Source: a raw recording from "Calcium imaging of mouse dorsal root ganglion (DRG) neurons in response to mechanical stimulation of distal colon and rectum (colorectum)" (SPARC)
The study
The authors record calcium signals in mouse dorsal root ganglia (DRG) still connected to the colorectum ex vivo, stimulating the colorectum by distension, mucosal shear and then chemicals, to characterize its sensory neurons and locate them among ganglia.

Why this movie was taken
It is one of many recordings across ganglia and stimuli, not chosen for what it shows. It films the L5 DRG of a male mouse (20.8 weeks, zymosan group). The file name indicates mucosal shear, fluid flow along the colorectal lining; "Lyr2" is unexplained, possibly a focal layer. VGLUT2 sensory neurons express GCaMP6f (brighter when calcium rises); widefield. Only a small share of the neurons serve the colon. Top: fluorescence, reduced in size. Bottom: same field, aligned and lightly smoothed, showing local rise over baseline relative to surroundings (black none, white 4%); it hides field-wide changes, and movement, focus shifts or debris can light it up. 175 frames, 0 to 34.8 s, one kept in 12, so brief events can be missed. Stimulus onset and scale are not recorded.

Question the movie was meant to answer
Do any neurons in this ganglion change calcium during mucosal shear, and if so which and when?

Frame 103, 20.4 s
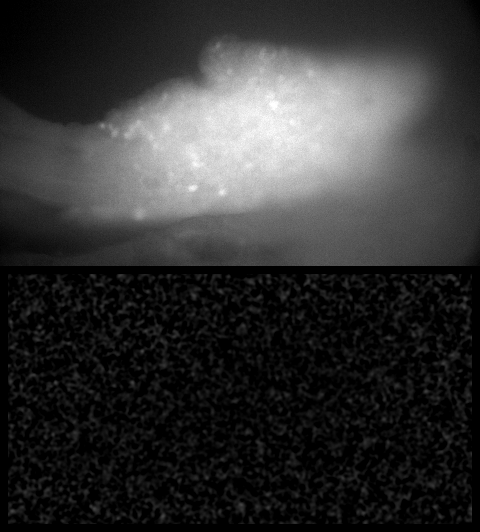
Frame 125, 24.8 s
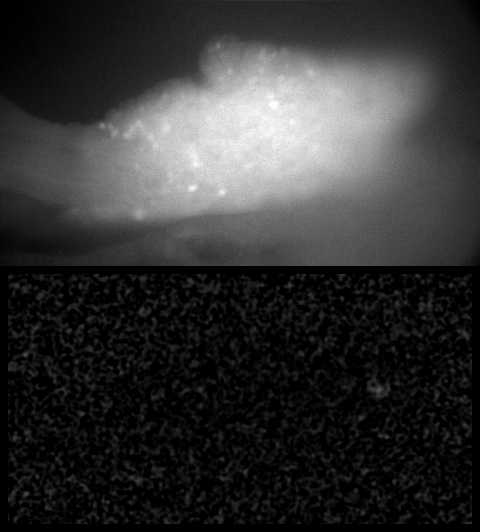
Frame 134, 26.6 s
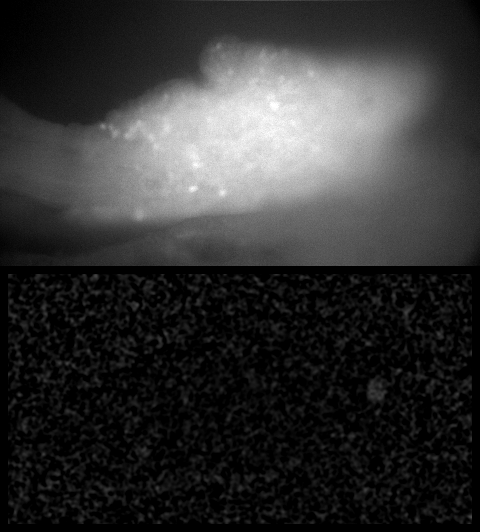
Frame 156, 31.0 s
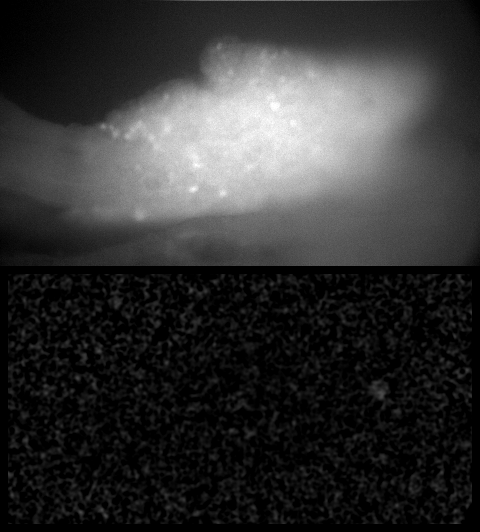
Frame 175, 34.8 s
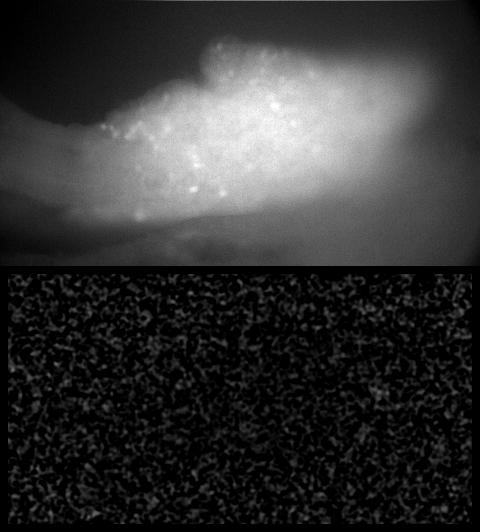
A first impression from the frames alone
One deep neuron (or a tight group) switches to a calcium plateau that lasts to the end of the recording. Seen: a rounded patch appears in the local-rise map by 23.8 s, is absent at 16.0 and 19.8 s, and keeps its place in every sheet frame to 34.8 s, though stronger noise breaks it up in the last one. The notes put it near 1%. It begins while the tissue is still and survives the whole-ganglion return at about 26.4 s, which argues against focus or alignment. Known: GCaMP6f normally falls within a second or so after a brief burst, so 11 s suggests repeated firing or slow calcium release, for example from mitochondria. Inference: if the displacement from 4.4 to 26.4 s marks flow, the cell starts about 19 s in and continues more than 8 s beyond it. That suits spontaneous firing, delayed recruitment or afterdischarge in a sensitised neuron better than a mucosal ending following shear. Haze would dilute a larger true change.

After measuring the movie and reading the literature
Deep sensory neuron turns on, outlasting gut flow
One blurred, probably deep nerve cell brightened briefly twice and then stayed brighter for the last 11 seconds of the recording, which is more like ongoing activity of its own than a response to fluid flowing through the gut, although the cause was not tested.

What could not be tested comes first: there are no spikes at this frame rate, no stimulus record, no nerve block, no colonic label and no matched saline L5 recording. The cause is therefore inferred.

What is seen is solid. At one blurred site in the far half of this L5 ganglion, fluorescence in the unfiltered panel rises by about 1.1 % at 23.4 s and holds to the end. None of 221 overlapping control sites shows so large a step at any time (0.81 % against a largest 0.32 %). The patch is 16-17 px wide against 6-7 px for most in-focus cells measured, so it is one deep cell or a tight group. Movement does not explain it: the tissue is still at onset, the two tissue jumps change the site by 0.1 % or less after alignment, and the rise remains between nearly undisplaced periods. A fitted drift of about 3 px in the blur is the one measurement leaning the other way.

The plateau is not the first event. A small rise at 0.8-2.0 s precedes tissue displacement and exceeds every control bump at any time. A larger rise at 20.6 s partly falls back before the plateau; it is clearly above the earlier baseline, but as a separate bump it is not exceptional (9 of 221 controls). If displacement marks flow, the cell was active before flow, quiet through about 16 s of it and unchanged by its end. 

One neighbour, site B, was active before, during and after flow in the Lyr1 movie and in both distension movies. It shows that ongoing activity exists in this ganglion, not that the studied cell has it. The studied site was silent in 3 of 3 sibling movies, which counts somewhat against a spontaneously active cell, though focus differs and activity can be intermittent.

I favour ongoing firing, at about 60 %. The authors report that the signal falls back in 1-2 s and summates above 0.5 Hz, so continued firing would suffice. Delayed recruitment by shear keeps about 18 %: both main rises begin during the presumed flow. Against it are the delay, the pre-flow event and the rarity of colorectal cells in L5 (7 of 791, none shear-responsive). Non-spike calcium keeps about 12 %. Zymosan sensitisation cannot be judged; the saline S1 movie is not a clean control.

The source text I read does not describe this cell, and figures were unavailable. Spontaneous DRG calcium activity is in print, with its peripheral origin tested by lidocaine (PMC11017743). What is left is one more example in an ex vivo colorectal preparation, and a caution that a single sweep can mistake ongoing activity for a shear response.

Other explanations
1) Delayed recruitment by shear with afterdischarge: about 18 %. For: both main rises begin during presumed flow, persistence after it, zymosan group, silent in both distension movies as a mucosal afferent would be. Against: about 16 s delay, pre-flow transient, no change at flow end, no response in Lyr1 shear (another focus could hide it), and 0 of 7 L5 colorectal afferents in the 2019 paper were shear-responsive (7 of 791 in L5). The 2021 paper does count L5 as a colorectal ganglion. 
2) Slow non-spike calcium or a damaged cell: about 12 %. For: flat plateau, no spike-like steps. Against: abrupt step, earlier reversible transient. Not separable at 5 frames/s. 
3) Non-neuronal source: about 4 %; the VGLUT2-driven indicator makes it unlikely (established knowledge). 
4) Focus, alignment, dust or debris: about 5 %. For: 3.2 px fitted drift. Against: controls, still tissue, unaligned trace. In the 20200312 movie a rising/darkening pair at 229,176 and 210,172 may be such an artefact.

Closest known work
Nearest: PMC11017743 (opened, passages): spontaneous calcium transients in mouse L4 DRG in vivo, 32 % of neurons after CFA, about 10 % in controls; nerve lidocaine blocked 92 % of spontaneous transients in CFA mice and revealed a lower true baseline. Same kind of event; differs in GCaMP6s, paw/joint inflammation, in vivo, cause tested. What is left as new here: one example in an ex vivo L5 ganglion attached to colorectum, cause untested. 
PMC7991386 (opened, source) and PMC6513768 (opened, passages): same preparation, 1-2 s decay, summation above 0.5 Hz, evoked activity; no spontaneous plateau in passages seen. PMC5117853 (opened, keyword passages): inflammatory soup alters cutaneous afferents; no plateau found there. PMC12140901, PMC5898788: search abstracts only.

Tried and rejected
Motion/alignment: unaligned trace, jumps at 4.4 and 26.4 s. Ring bias: radial profile, several disc sizes. Chosen-window bias: all-time bump and step scan in 221 controls; plateau and pre-flow transient survive, the 20.6 s rise as a separate bump does not. Simultaneous filming of Lyr1 and Lyr2: site B traces do not match (r -0.36 shear, 0.13 distension) and distension displacements start at different times, so treated as separate sweeps. Spike-like steps: not found. Positive control: the same scan recovers site B's events in Lyr1 shear. Slow trends at 250,166 and 218,149 recur in both Lyr2 movies, so read as drift or bleaching. Processing: the local-rise panel's filtering did not create the rise, since the unfiltered panel shows it; spatial reduction dilutes it; keeping 1 frame in 12 hides spikes and could make rapid repeated events look like a smooth plateau, but cannot create an 11 s rise at one place.

